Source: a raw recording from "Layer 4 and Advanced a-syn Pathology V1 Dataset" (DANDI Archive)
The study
Alpha-synuclein preformed fibrils, which seed Lewy-like aggregates, were injected into mouse primary visual cortex (V1). Neuronal calcium was then imaged there in living mice, in layer 4 at 3-6 months after injection and in a second mouse line at a later stage.

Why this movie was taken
It is one of many recordings collected to follow V1 activity, and was not chosen for what it shows. It shows Scnn1a-Cre:GCaMP8s mouse 1998 at 6 months; the file does not say whether this mouse got fibrils or was a control. Two-photon imaging of GCaMP8s, mainly in layer 4 excitatory neurons: brighter when they fire; aggregates are not labelled. The run is labelled DG, read as drifting gratings; stimulus times are not stored. Left: fluorescence, fixed contrast. Right: same field, dF/F above each pixel's 30th percentile in this clip, 0% (black) to +106% (white); fine speckle is noise, embossed edges are tissue motion. Raw frames 685-1284 of 1500, taken at 10 Hz, were averaged in fours: 150 frames, 0.4 s apart, 0 to 59.6 s of the clip. Frames were rigidly aligned (largest shift 1 px), resized and smoothed; bleaching was not corrected. Brief events are blurred by averaging. Scale not recorded; the picture may be rotated or mirrored.

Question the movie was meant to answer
Which cells, if any, change in brightness during this visual stimulation run, when, and are the changes individual or shared across the field?

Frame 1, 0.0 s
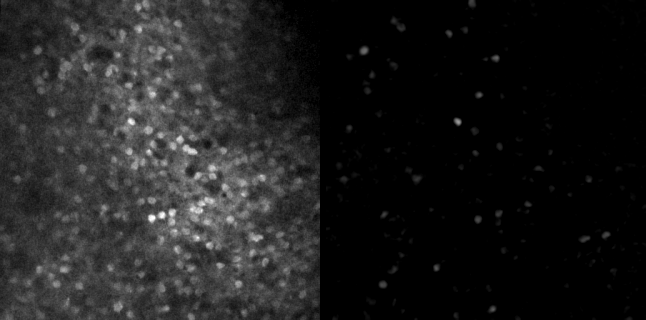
Excitatory neurons in layer 4 of mouse V1 fill this field, their round somata packed into a brighter band and set in a haze of out-of-focus cells and neuropil. Dark gaps among them are probably blood vessels or cells lacking the indicator. Layer 4 is a main cortical target of visual thalamic input. In healthy mouse V1, many of its neurons prefer particular grating orientations or directions, so each drifting grating should recruit a scattered subset. Spikes admit calcium, which binds GCaMP8s and brightens the soma, then fades as calcium is cleared. The recording probes this responsiveness at a stage when seeded alpha-synuclein could have altered it, though neither aggregates nor this mouse's treatment can be read here.

The network is now sparsely active. A few dozen scattered somata sit above their own baselines, most only weakly, while the surrounding neuropil lies a few percent below its baseline, arguing against a field-wide surge. The strongest are one cell in the central band and another outside it, beyond the upper dark gap; they may be firing now or still clearing calcium from spikes before the clip. Resting brightness is a poor guide to activity: of two adjacent, very bright somata, one is modestly elevated and the other barely, so indicator level or sustained calcium probably sets much of that difference.

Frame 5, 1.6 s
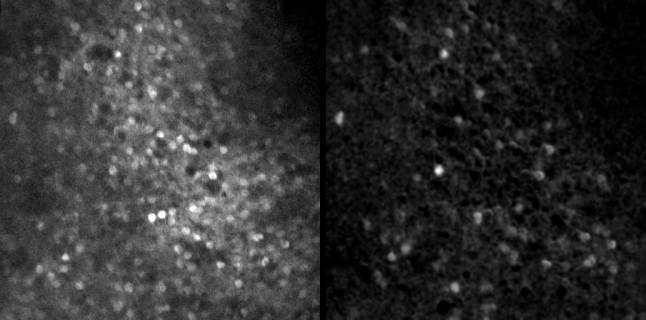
Layer 4 moves from sparse activity to a broader, shared rise, with a new set of neurons on top. From 0.8 s the neuropil lifts weakly over most of the labelled tissue and keeps rising to 1.6 s. Individual somata join at staggered times: one beside a dark gap is already bright at 0.8 s, one left of the central band climbs to become the strongest by 1.2 s, and another near the field edge appears at 1.2 s. Meanwhile the two strongest starting cells fade, consistent with calcium clearing after earlier spikes.

A selective subset above diffuse neuropil activity would fit thalamic and recurrent input arriving at a grating onset, but a change in arousal or movement could also raise the neuropil, and stimulus times are unknown. By 1.6 s embossed edges and softened somata show that tissue moved, so part of the late rise may be a focus shift. The isolated somatic increases that began earlier are stronger evidence of firing.

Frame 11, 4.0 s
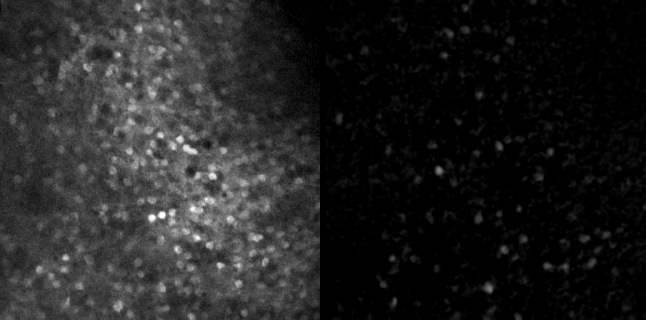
The shared activation of layer 4 crests and then subsides. Neuropil stays raised through 2.0–2.4 s, most clearly around the right-central cells, then falls steadily to near baseline by 4.0 s. It persists after the motion edges soften, so tissue movement alone is unlikely to explain the rise.

Individual neurons keep their own timing within it. One beside a dark gap peaks at 2.0–2.4 s, with faint strands around its soma at 2.0 s that may be calcium-filled dendrites, and has nearly faded by 4.0 s. The neuron left of the central band stays strongest until 3.6 s, longer than one brief burst would probably sustain, so it likely kept firing before its calcium was cleared. Near the lower edge, one neuron fades while its neighbour brightens by 2.8 s and remains active as the neuropil declines.

A grating ending, adaptation or falling arousal could each explain the shared decline; the late neighbour suggests different stimulus preference or spontaneous firing.

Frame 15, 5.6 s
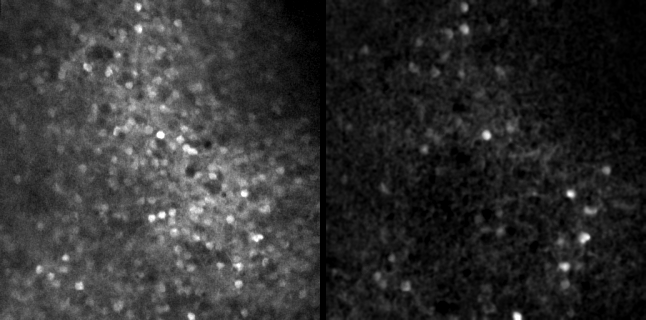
Layer 4 begins a second round of activity, this time starting locally and then spreading. At 4.4 s, while most of the field is still near baseline, a neuron at the lower edge and one in the lower right part of the labelled tissue brighten sharply. A thin strand from the latter is probably a calcium-filled dendrite, supporting real firing. By 4.8 s nearby neurons and neuropil join them, and by 5.2–5.6 s weak neuropil elevation reaches most of the labelled tissue. A central-band neuron becomes strong at 5.2 s, and another right of the band at 5.6 s.

The strongest cells differ from those in the first rise; the long-lasting neuron left of the band has faded. A new grating engaging differently tuned neurons would fit, with arousal a possible contributor to the neuropil. The early cluster may share local or retinotopically matched input, though stimulus timing is unknown. Round, isolated somata brightening at different times argue against motion as the main cause.

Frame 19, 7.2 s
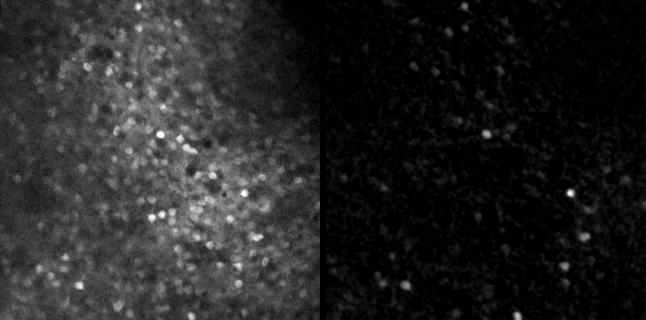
The second shared activation of layer 4 peaks and then collapses, leaving a few neurons still active. Neuropil calcium is highest at 6.0 s, most clearly in the upper and central tissue, has dropped by 6.4 s and is near or below baseline at 7.2 s. Motion streaks appear only at 6.8 s, after the fall began, so movement did not start it.

The central-band neuron and the one right of the band outlast this decline; the first dims only by 7.2 s. GCaMP8s signals from a few spikes usually fade faster, so both probably kept firing. The lower-right group and the lower-edge neuron fade more gradually, while one at the lower left strengthens by 6.4 s and persists. Two weaker cells beside the central neuron stand out at 6.4 s, then fade.

The two neuropil peaks lie about 4 s apart, which could reflect repeated gratings, but two cycles cannot exclude fluctuating arousal. Sustained, cell-specific firing would fit preferred-stimulus drive.

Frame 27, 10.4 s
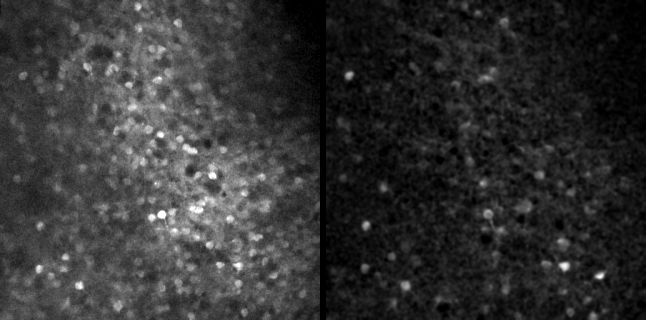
Layer 4 falls quiet and then enters a third shared activation with a partly new set of neurons. After a slight neuropil lift in the upper tissue at 7.6 s, almost the whole field sits at or below baseline at 8.4–8.8 s, while the central-band neuron and the one to its right fade slowly, consistent with firing ending and calcium clearing. Neuropil then rises broadly by 9.2 s; embossed edges show some tissue motion, but the elevation persists to 10.4 s.

Individual neurons emerge by 10.0 s: isolated cells toward the left edge, and a faintly ring-shaped soma in the lower band with a thin process. The ring, only slightly stronger at the rim than at the centre, would fit indicator partly excluded from the nucleus, and the process is probably a calcium-filled dendrite. One lower-right neuron and one at the lower left, both active in the previous round, brighten again, while a neuron near the lower-right corner peaks at 10.4 s. Several somata stay dark within the raised neuropil, so recruitment remains selective. The three rises begin near 1, 5 and 9 s, a spacing of about 4 s that strengthens the case for repeated gratings, without excluding arousal.

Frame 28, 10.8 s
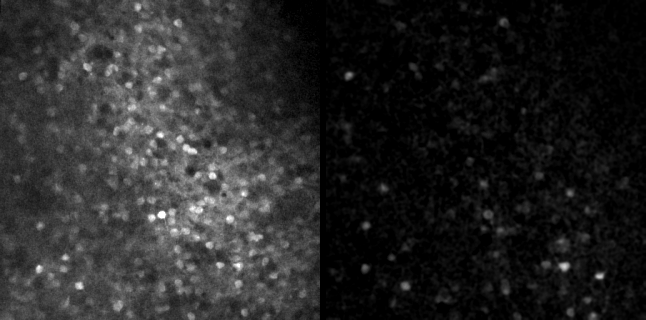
The third shared activation of layer 4 collapses within one 0.4 s step. Neuropil calcium falls to about a third of its raised level across the whole labelled tissue, while the selectively recruited neurons keep much of their signal. The bright lower-right neuron and the one near that corner stay strong, as does the lower-left cell. The leftmost isolated neuron dims, and a neuron to the right of the central band stands out more clearly as its surroundings darken, probably still firing.

Such an abrupt, uniform drop is faster than the earlier declines. GCaMP8s loses half its signal in about 200 ms in mouse brain (PMC10060165), so a shared input that stops could let the diffuse signal fall this fast while strongly driven somata are still clearing calcium; a small shift in imaging depth may also contribute. The ring-shaped soma loses about 40% of its rise and its thin process dims with it, remaining only faintly visible. Soma and process falling together fit calcium leaving one cell, though the process was only slightly brighter than its surroundings.

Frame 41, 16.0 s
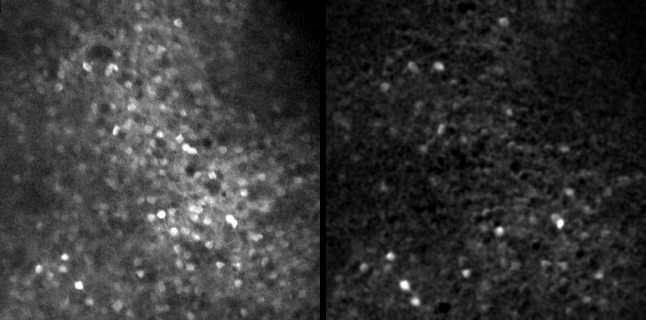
Layer 4 falls silent, then recruits a fourth and especially clear set of neurons. The neuropil settles to baseline by 12.0–12.4 s and the bright lower-right neuron fades gradually, consistent with calcium clearance after firing stops. By 13.6 s a scattered group is strongly active, including a neuron beside the large upper dark gap, one right of the central band and others in the lower tissue, with a neuropil lift that began at 12.8 s. This onset keeps the roughly 4 s rhythm, strengthening the case for repeated gratings, and the new membership fits a different preferred stimulus.

At 15.2 s the neuropil is near baseline again while these somata remain bright, so their activity is not simply neuropil contamination. By 16.0 s the cells near the gap and right of the band have dimmed, but the lower-left neuron and one right of centre brighten again, probably from renewed firing. The accompanying field-wide lift, the largest so far, carries embossed edges, so tissue motion probably contributes.

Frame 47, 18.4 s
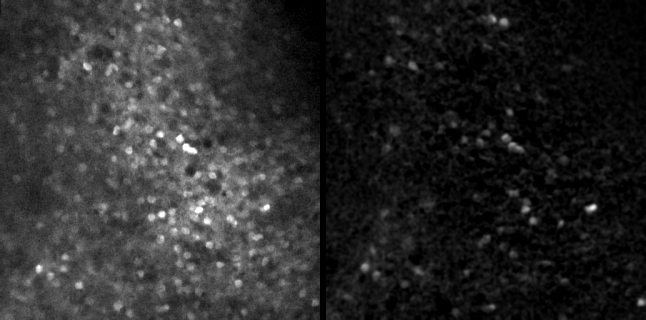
Layer 4 passes activity from one group of neurons to another beneath a strong shared neuropil rise that is waning by 18.4 s. Neuropil and tissue motion peak together at 16.4 s, but the diffuse signal outlasts the embossed edges and crests again at 17.6 s, so calcium probably contributes. The right-of-centre neuron and lower-left cells fade gradually, as expected when calcium is cleared after firing slows. Meanwhile a neuron beside the upper dark gap peaks around 16.4–16.8 s and one at the lower-right corner slightly later.

A neuron at the right margin of the labelled tissue emerges at 17.2 s, becomes the strongest by 17.6 s and stays bright as the neuropil falls, pointing to cell-specific firing. Bright central-band somata also rise together at 17.6 s, so even cells with high resting fluorescence can respond.

The second crest comes about 4 s after the 13.6 s activation, in step with the earlier rhythm, whereas the motion-marked first crest comes early. A new stimulus engaging differently tuned cells would fit, with movement or arousal adding to the early part.

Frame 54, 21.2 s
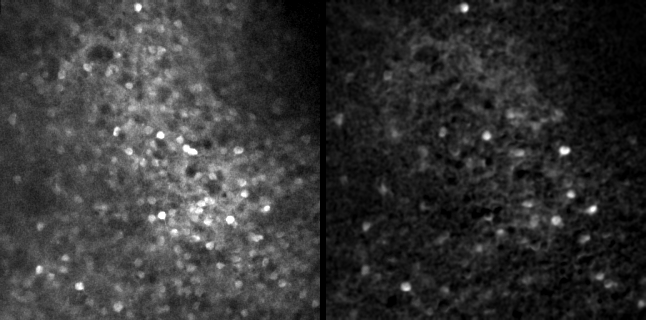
Layer 4 falls silent by 19.2 s, then builds another shared activation in which individual neurons lead and the neuropil follows. The neuron at the right margin dims but never returns to baseline, then strengthens again by 20.4 s, so renewed firing is more likely than slow calcium clearance alone. A lower-edge neuron brightens by 20.0 s and soon fades. By 20.4 s a scattered group joins, including a central-band neuron, one at the upper edge and one at the lower left. Another right of the band appears only at 20.8 s and is among the strongest at 21.2 s.

Neuropil lifts faintly in the upper tissue at 20.4 s and clearly by 21.2 s, when several somata remain dark within it. Slight tissue motion may add to this rise, but cannot explain the isolated cells that preceded it. Selective visual drive would fit, with recurrent activity or arousal perhaps contributing to the later neuropil signal.

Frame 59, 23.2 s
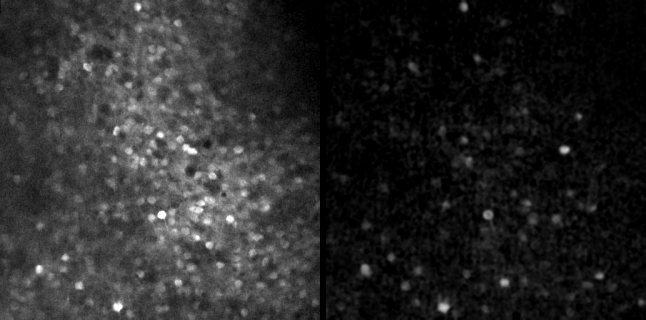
Layer 4's shared activation crests once more and then winds down while the active set turns over, with some neurons starting to fire as the field quiets. Neuropil calcium eases after 21.2 s, returns to its highest level of this round at 22.4 s with embossed motion edges, then falls to a weak elevation by 23.2 s. The upper-edge, right-margin and central-band neurons fade gradually, as expected when calcium is cleared after firing slows.

The neuron right of the band stays the strongest until 22.8 s and dims only at 23.2 s, so it probably kept firing. A neighbour of the central-band cell rises as that cell fades, peaking at 22.4–22.8 s. A lower-edge neuron switches on abruptly at 22.8 s, well above the falling neuropil, so it cannot be neuropil contamination; it is already fading at 23.2 s.

A bright soma in the lower band lifts at 22.0 s and reaches about 50% above baseline by 22.4–23.2 s, only slightly more at its rim than its centre. A thin process brightens with it, which supports calcium entry although the step coincides with motion. Late recruits could prefer another grating phase, respond to stimulus offset or fire spontaneously.

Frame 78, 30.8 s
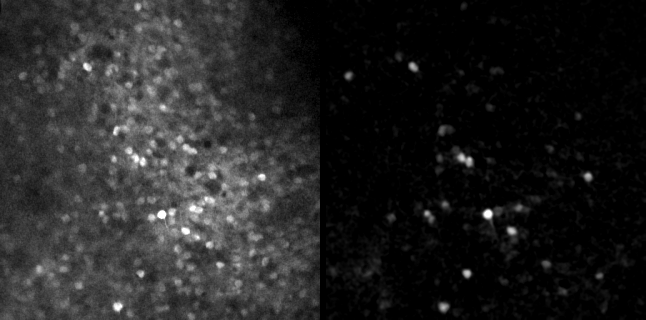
Layer 4 goes through two more rounds of shared activity, cresting near 26.0 s and 30.0 s, separated by a near-silent field at 28.0–28.8 s, while one lower-band neuron stays active throughout. That cell jumps to near the display ceiling at 24.4 s, and a thin process, probably a dendrite, lights up with it well above its surroundings. This supports real calcium entry over motion. Soma and process dim by 28.8 s, then strengthen again by 30.0 s, suggesting renewed firing rather than one slow decay.

Other neurons keep their own timing. A lower-right cell peaks near 26.0 s and fades, a central-band cell lasts through 27.6 s, and the lower-edge neuron brightens again from 27.2 to 28.4 s, as the field falls quiet. The second rise recruits a partly new set, including the neuron beside the upper dark gap, and a hazy lower-left patch that may be out-of-focus activity or a depth shift. By 30.8 s neuropil is back at baseline, but many recruits remain bright. The two crests lie about 4 s apart, fitting selective drive by successive stimuli, although stimulus timing remains unknown.

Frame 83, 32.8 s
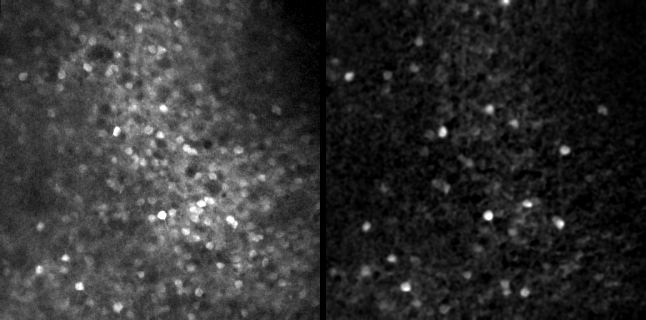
Layer 4 hands activity from one set of neurons to another, with individual cells again leading the shared rise. The central-band pair, the neuron beside the upper dark gap and two lower-edge cells fade over 1–2 s, as expected when calcium is cleared after firing slows. Before they finish, a neuron at the left edge of the band, moderately active since 27.6 s and nearly faded by 31.2 s, rebounds within one step at 31.6 s and keeps climbing, so it probably fired again. A weak neuropil lift at 31.6 s has largely subsided by 32.0 s.

Lower-left cells and a pair at the right of the band strengthen from 32.0–32.4 s. By 32.8 s neuropil rises broadly and more neurons join, including one at the upper edge. The far-left neuron dims and then recovers, so it probably fired again too. Slight motion may add to the diffuse signal, but not to these isolated onsets.

The long-active lower-band soma stays near the display ceiling, which could hide a decline; its process is fainter by 32.8 s, so calcium may already be falling. Overlapping sets would fit changing visual drive, or spontaneous firing.

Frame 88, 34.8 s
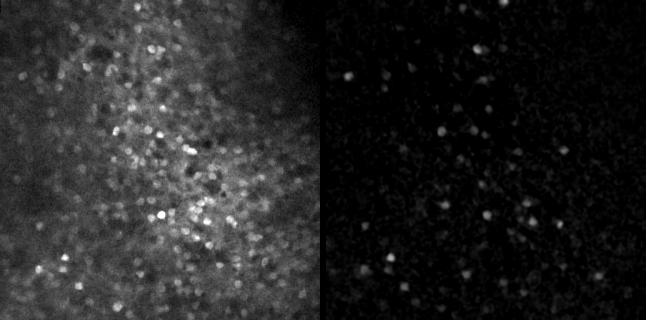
Layer 4 completes this handover, then winds down almost everywhere. The neuron at the left edge of the band, the pair at its right and one lower-left cell fade over 1–2 s, as expected when firing slows and calcium is cleared. The long-active lower-band soma now dims too, supporting the earlier suspicion that its calcium was already falling.

New neurons replace them while neuropil stays weakly raised: two central-band neighbours by 33.2–33.6 s, a pair in the upper band from 33.6 s and another lower-left neuron peaking near 34.0 s. One upper-band cell strengthens until 34.4 s while its partner weakens, so even adjacent cells keep separate timing. A few lower-band and lower-right neurons join as the neuropil falls.

Neuropil eases over about 1 s to near baseline at 34.8 s, and most active somata dim together. So gradual a decline fits shared drive ending, with calcium clearing, better than a sudden change of imaging depth.

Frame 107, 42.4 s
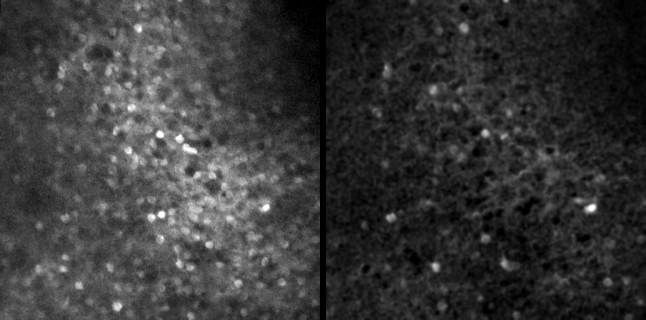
Layer 4 runs through one selective round of firing, falls quiet, then starts a second that begins locally and spreads through the neuropil. After near-silence at 36.0 s, scattered neurons brighten by 37.2 s, including cells at the left edge of the band, in its centre and to its right, while neuropil stays near baseline. A few lower-band cells join by 38.4 s, and most fade by 40.0 s, as expected when firing slows and calcium is cleared. The lower-edge neuron fires on its own at 40.0–41.2 s, starting while the field is near-silent.

By 41.2 s, one neuron near the right of the labelled tissue becomes the brightest responder, within a patch of weakly raised neuropil. Neighbouring processes or out-of-focus cells probably share its input, much as in the local start at 4.4 s. It stays near the display ceiling at 42.4 s, suggesting continued firing.

Neuropil then jumps field-wide at 42.4 s, to about 20% above baseline, as a fine mesh, probably of dendrites and axons, with many somata raised less than the tissue around them. Grating drive or arousal could activate these processes while many cell bodies fire little, though a small shift of the tissue may deepen the contrast.

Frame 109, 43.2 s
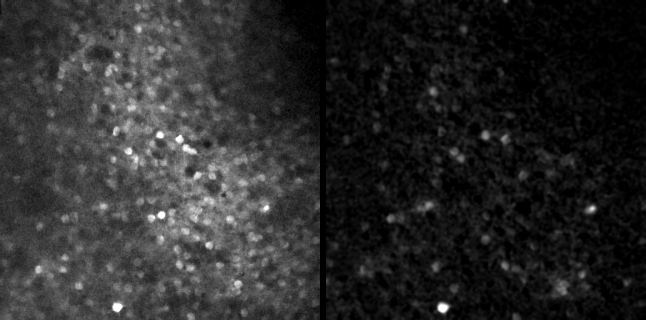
Layer 4's shared activation collapses while a few neurons take over the firing. A lower-edge neuron, only faintly raised at 42.4 s, jumps to near the display ceiling by 42.8 s, while neuropil is still at its peak, and stays there as its surroundings darken, so it is probably firing strongly and not reflecting neuropil. Two adjacent cells left of the central band and one in the lower-left tissue also emerge at 42.8 s and persist. The neuron near the right dims but remains active, while the upper-edge cell fades almost to baseline, consistent with calcium clearance after firing slows.

Neuropil carries embossed motion edges at 42.8 s, then loses more than half its rise by 43.2 s, even in the weakly labelled upper-right tissue. Shared input stopping could do this, because GCaMP8s loses half its signal in about 200 ms in mouse brain (PMC10060165). The fine mesh and a wavy process fade too, so tissue displacement may have contributed to the earlier pattern. The persistent somata still indicate selective, cell-specific activity.

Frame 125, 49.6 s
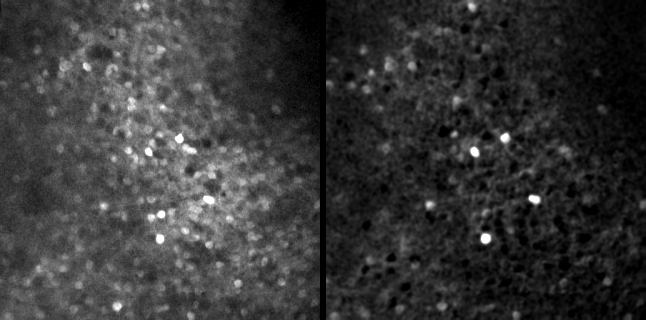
Layer 4 falls nearly silent, fires in a spatially clustered round, quiets again, then begins another activation dominated by a few strong neurons. At 44.4 s almost nothing exceeds baseline except the lower-edge neuron, which stays moderately bright through 49.6 s, suggesting continued firing. From 45.2 s the next round begins; a lower-band neuron reaches the display ceiling by 45.6 s, and at 46.0 s a group of neighbours in the upper-central tissue peaks with patchy neuropil around them. Orientation preferences are largely intermixed in mouse V1, with only weak clustering (PMC4974656), so this patch may reflect shared retinotopic or local input more than shared tuning. Most of these cells fade by 47.6 s.

Neuropil jumps again at 48.4 s, and four somata then reach the ceiling one after another: one at the right at 48.8 s, a lower neuron from near baseline at 49.2 s, and a central-band pair by 49.6 s. One of that pair was active in the previous round and near baseline at 48.4 s, so it probably fired again. Such staggered onsets point to cell-specific firing. Many other somata are raised less than the neuropil, as at 42.4 s, and a small tissue shift may exaggerate the mesh.

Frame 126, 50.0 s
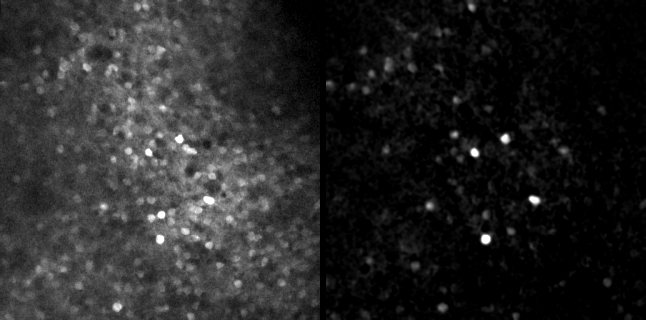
Layer 4's diffuse activity collapses within one 0.4 s step, leaving a few strongly driven neurons. All four strongest somata, two of them in the central band, stay at or near the display ceiling although the surrounding neuropil returns to near baseline. Their signal is therefore their own calcium, probably from continued firing, though saturation could hide a modest decline. Weaker cells in the upper left and beside the central pair also persist, so the active set is larger than those four.

The field-wide brightness falls by about 15% of baseline, the largest single step so far. A shared input could end this quickly, because GCaMP8s decays fast. A wavy process fades in the same step, as at 43.2 s, which could mean the tissue moved. However, part of the fine light-and-dark pattern among inactive cells survives the drop, so a simple return of the tissue to its earlier depth does not explain it. Calcium and displacement probably both shaped the 49.6 s rise, and the isolated somata remain the better evidence of selective firing.

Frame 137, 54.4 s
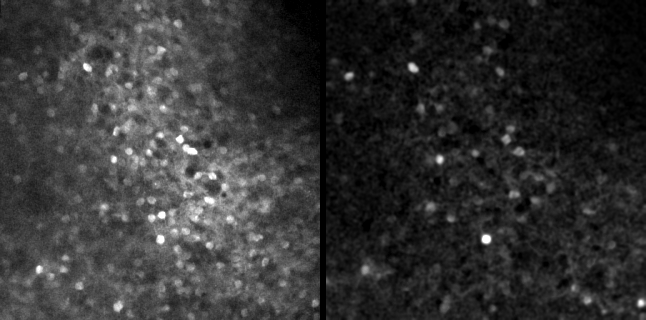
Layer 4 winds down to near-silence at 52.0 s, then builds another shared activation with a largely new set of neurons. Of the four strongest cells, the right-hand one and one of the central-band pair fade over about 2 s, while the other central cell stays bright until 52.0 s and is weak by 53.6 s. These staggered declines fit firing that stops at different times, followed by calcium clearance. The lower neuron remains near the display ceiling, dipping slightly around 52.0–52.8 s, so it probably kept firing. A lower-edge neuron strengthens at 51.6–52.0 s, when neuropil is lowest, and then fades.

Neuropil lifts from 52.8 s. The neuron beside the upper dark gap and one at the lower-right corner are bright by 53.6 s; a far-left neuron and one left of the central band are strong by 54.4 s. Motion streaks at 50.8 s were brief, whereas this rise is gradual and lacks clear embossing, so calcium probably contributes more than at 49.6 s. Changing grating drive would fit, but arousal could also raise the neuropil.

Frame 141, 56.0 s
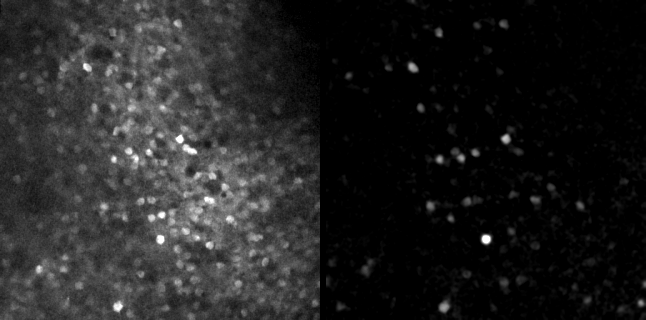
Layer 4 adds new neurons to its shared activation, then quiets across the whole field. The far-left neuron, the one left of the central band and the one at the lower-right corner fade, mostly after 55.2 s and over about 1 s, as expected when firing slows and calcium is cleared. Meanwhile a central-band neuron climbs from 54.8 s to near the display ceiling at 55.2 s, two adjacent cells left of the band join it, and a lower-edge neuron strengthens. A neuron to the right of the band appears only at 55.6 s as neuropil falls, so it is probably firing on its own schedule.

Neuropil dips at 54.8 s, returns as a mesh at 55.2 s, then drops to or below baseline by 56.0 s, even in weakly labelled tissue. That flicker suggests some tissue displacement on top of declining input. The lower neuron has stayed near the ceiling since 49.2 s, across successive neuropil rises, so its firing or calcium load is probably sustained independently of the shared signal; this alone cannot be called pathology.

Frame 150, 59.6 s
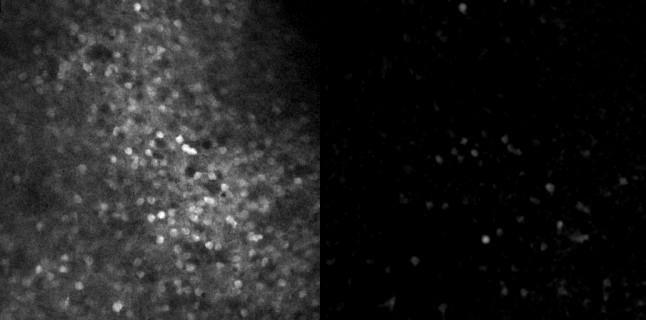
Layer 4 passes through one last, brief shared activation and ends the clip nearly silent. The upper-left and strongest central-band neurons fade by 57.2–57.6 s, as expected when calcium is cleared after firing slows. A lower-right neuron emerges at 56.8 s, before the diffuse rise. Upper-edge and lower-left neurons join at 57.2 s, and a second lower-left cell at 57.6 s. Neuropil lifts with embossed edges at 57.2 s, but stays raised as they soften at 57.6 s, so input or arousal probably adds to motion. It fades by 58.4 s and is at or below baseline by 59.2 s.

The lower neuron, near the ceiling since 49.2 s, finally dims from 58.4 s. This decline favours prolonged firing that stopped over a permanent calcium overload.

Across the clip, individually timed responses sit on shared neuropil fluctuations that recur about every 4.0 s, and new somatic responses gather in the same part of that cycle. Tissue shifts show no such rhythm, so motion is not its source. A regular stimulus cycle is the likeliest cause, but stimulus times are needed to establish tuning, and no effect of alpha-synuclein can be inferred.

